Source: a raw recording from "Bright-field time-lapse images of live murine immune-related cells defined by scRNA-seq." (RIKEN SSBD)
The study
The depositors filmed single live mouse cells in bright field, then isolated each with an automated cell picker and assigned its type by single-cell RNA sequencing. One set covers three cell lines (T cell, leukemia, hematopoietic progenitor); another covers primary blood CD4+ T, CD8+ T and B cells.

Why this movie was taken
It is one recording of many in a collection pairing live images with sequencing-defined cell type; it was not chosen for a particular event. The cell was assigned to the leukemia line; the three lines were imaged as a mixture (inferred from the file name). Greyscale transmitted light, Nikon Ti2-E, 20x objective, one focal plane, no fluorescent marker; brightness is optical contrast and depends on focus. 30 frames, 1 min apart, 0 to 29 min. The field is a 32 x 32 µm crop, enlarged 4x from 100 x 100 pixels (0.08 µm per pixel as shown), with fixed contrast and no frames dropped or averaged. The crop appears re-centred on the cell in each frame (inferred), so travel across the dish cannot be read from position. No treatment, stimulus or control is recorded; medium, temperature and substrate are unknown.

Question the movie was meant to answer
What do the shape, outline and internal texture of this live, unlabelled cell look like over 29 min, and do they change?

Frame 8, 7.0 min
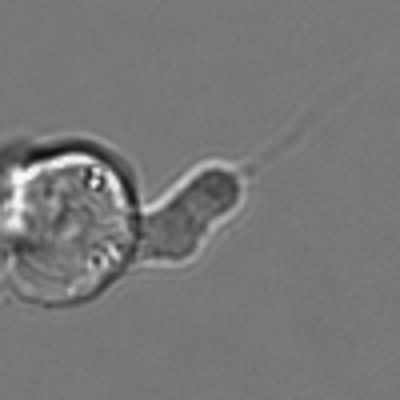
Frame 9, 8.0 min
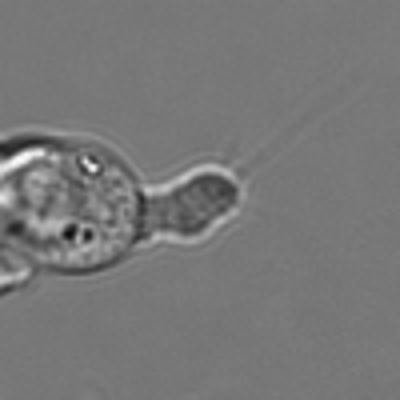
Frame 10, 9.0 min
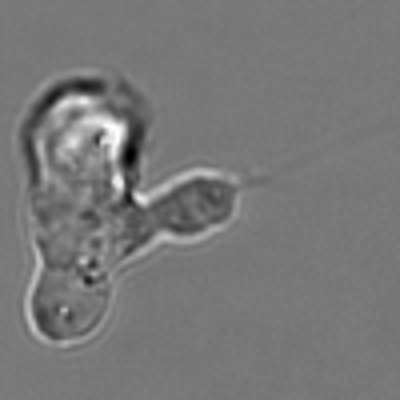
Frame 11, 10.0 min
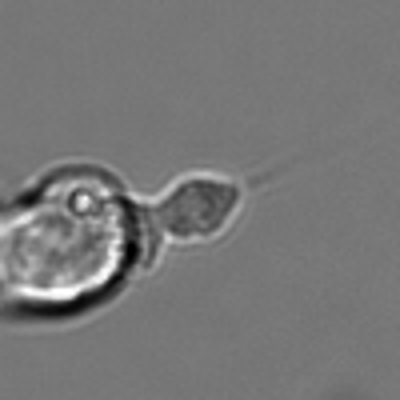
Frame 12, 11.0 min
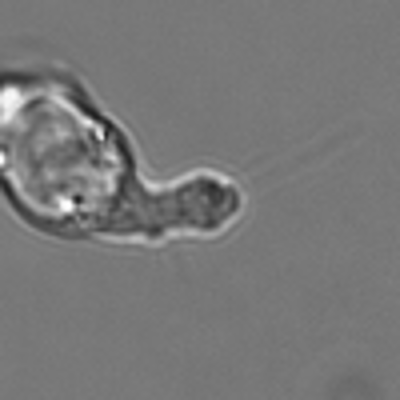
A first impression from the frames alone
Spread-contract alternation may recur about every 2-4 min after an initial long spread phase. Seen: from 7 min the body looks thick, rounded or strongly refractile at about 7, 10, 13-14, 17, 19, 22-23, 25 and, more weakly, 27 min. It looks flatter with resolved granules at about 12, 15-16, 18, 21, 24 and 26 min. The spacing of roughly 2-4 min is more regular than the notes, which discussed single cycles, acknowledged. Before this, the body stayed spread from 2 to 6 min, so there may be a switch from sustained spreading to repeated cycling around 6-7 min. Known: RhoA/actomyosin and calcium feedback can make cortical contraction pulse in other cells. Inference: this cell may have an excitable or oscillating cortex. One-minute sampling is close to the aliasing limit, and the thick/flat labels are my visual judgement.

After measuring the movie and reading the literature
Cell heaves and flattens, without a proven rhythm
One crawling mouse leukemia cell (1 of 4 leukemia-line cells examined) alternates between a thick, shiny and a flat look, but the apparent 2-4 minute rhythm is what unordered shape changes photographed once a minute would also show.

The boldest claim kept is that 1 cell, of 6 examined and 4 of its line, alternates between thick/refractile and flat appearances at one-minute scale. No rhythm is shown. The decisive tests, fast wide-field filming of several cells with a contractility reporter or ROCK inhibition, cannot be run on this archive.

The cell is polarised and amoeboid, with a persistent tail knob and trailing retraction fibres. Its body is sometimes a strongly refractile ball, sometimes flat with resolved granules, and it ruffles, bends and throws out round blebs. Measured contrast separates the reader's labels with probability 0.87-0.97 over the whole cell and 0.97-1.00 in a band at fixed distance from the knob. Labels and measure share the same pixels, and height is inferred. Minute-scale focus drift is unlikely: the knob does not follow the body, although its halo does drift slowly over the movie, and blur would have lowered it. Clipping is unrelated too.

The rhythm came out against the claim. Peaks average 3.00 min apart, exactly as when the same values are shuffled; spectral peaks and turning points are as expected by chance. The fixed-band measure agrees (spectral p 0.39-0.97). Leaning the other way, lag-3 autocorrelation is nominally positive (p 0.04-0.06 in two of three band measures) but gives p 0.27 after family-wise correction of the whole-cell measures and 0.15-0.65 over lags in the band. Power is limited: jittered cycles are often missed. A loose cycle is therefore unproven, not excluded.

The proposed switch at 6-7 min also fails. The whole-cell low-pass measure supports a flat 2-6 min stretch (p 0.001), but the fixed band does not (p 0.12-0.46), and the cell is thick at 0 min.

The raw data's excerpting matters. No frames were averaged, but the one-minute interval alone gives a 3-min spacing, and the crop jumps at 5 min from whole cell to tail knob, usually clipping the body at 5-13 and 17-28 min.

None of five other movies shows this cycle. One leukemia cell rounds and elongates irregularly; two stay round.

The record reports no cycle and carries no paper; searches found none. The nearest paper opened, PMC9090490, shows cycles of about 100 s in T cells, which one-minute frames would alias to 150 s. Nothing new is established here; mechanism is untested.

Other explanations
1) Real but loose or aliased contractile cycle, about 15%. For: positive lag-3 autocorrelation before correction; ~100 s cycles exist in T cells, and 100 s sampled each 60 s aliases to 150 s (arithmetic). Against: nothing survives correction; one cell; spacing equals the random value. Decisive test (faster frames, more cells, reporter, ROCK inhibition) cannot be run here.
2) Whole-field focus drift drives the alternation, under 5%. For: one focal plane; a slow drift in knob halo exists. Against: knob contrast does not follow the minute-scale alternation, although simulated blur would have lowered it (halo ratio 0.66 at 4 px). Gaussian blur is only a rough stand-in for defocus; there is no z-stack.
3) Crop clipping creates the alternation, under 5%. Against: unrelated to clipped length and present in a fixed band near the knob.
4) Switch from spreading to cycling at 6-7 min, about 5%. For: whole-cell low-pass p 0.001. Against: fixed band p 0.12-0.46, run length p 0.32, thick at 0 min. The crop jump at 5 min and change of visible area may contribute to the whole-cell result.

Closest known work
Nearest: PMC9090490 (opened, passages read): mouse CD8+ T cells in 3D matrix cycle between front-widening with uropod contraction and forward extension about every 100 s. Same: amoeboid cell with a rear tail, minute-scale shape alternation. Differs: primary T cells, 3D lattice light-sheet, several cells, reported autocorrelation. Left as new here: nothing established; only an unproven possibility in one leukemia cell.
PMC9395190 (opened, passages read): fibroblast contraction-extension cycles of about 5-8 min in matrix; other cell type, period and readout.
PMC4328143 (abstract in search only): cortical contractility fluctuations trigger a stochastic switch in zebrafish cells.
PMC7380942 (abstract in search only): Rac1/Rho oscillations drive protrusion and retraction; lead only.
PMC7010256 (abstract in search only): CLL cells polarise spontaneously; no cycle mentioned.

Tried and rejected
Area and eccentricity as cycle measures: body clipped in most frames; no significant spectral peak. First automatic tail mask: picked retraction fibres rather than the knob, so its tail correlation in a check is discarded and replaced by hand-placed knob positions checked on an overlay. Global defocus and clipping as causes: not supported. The switch: rejected after the fixed-band test. Correction to my first draft: 20 min ranks first or second on three of four measures and fourth on the other, not first or second on all.

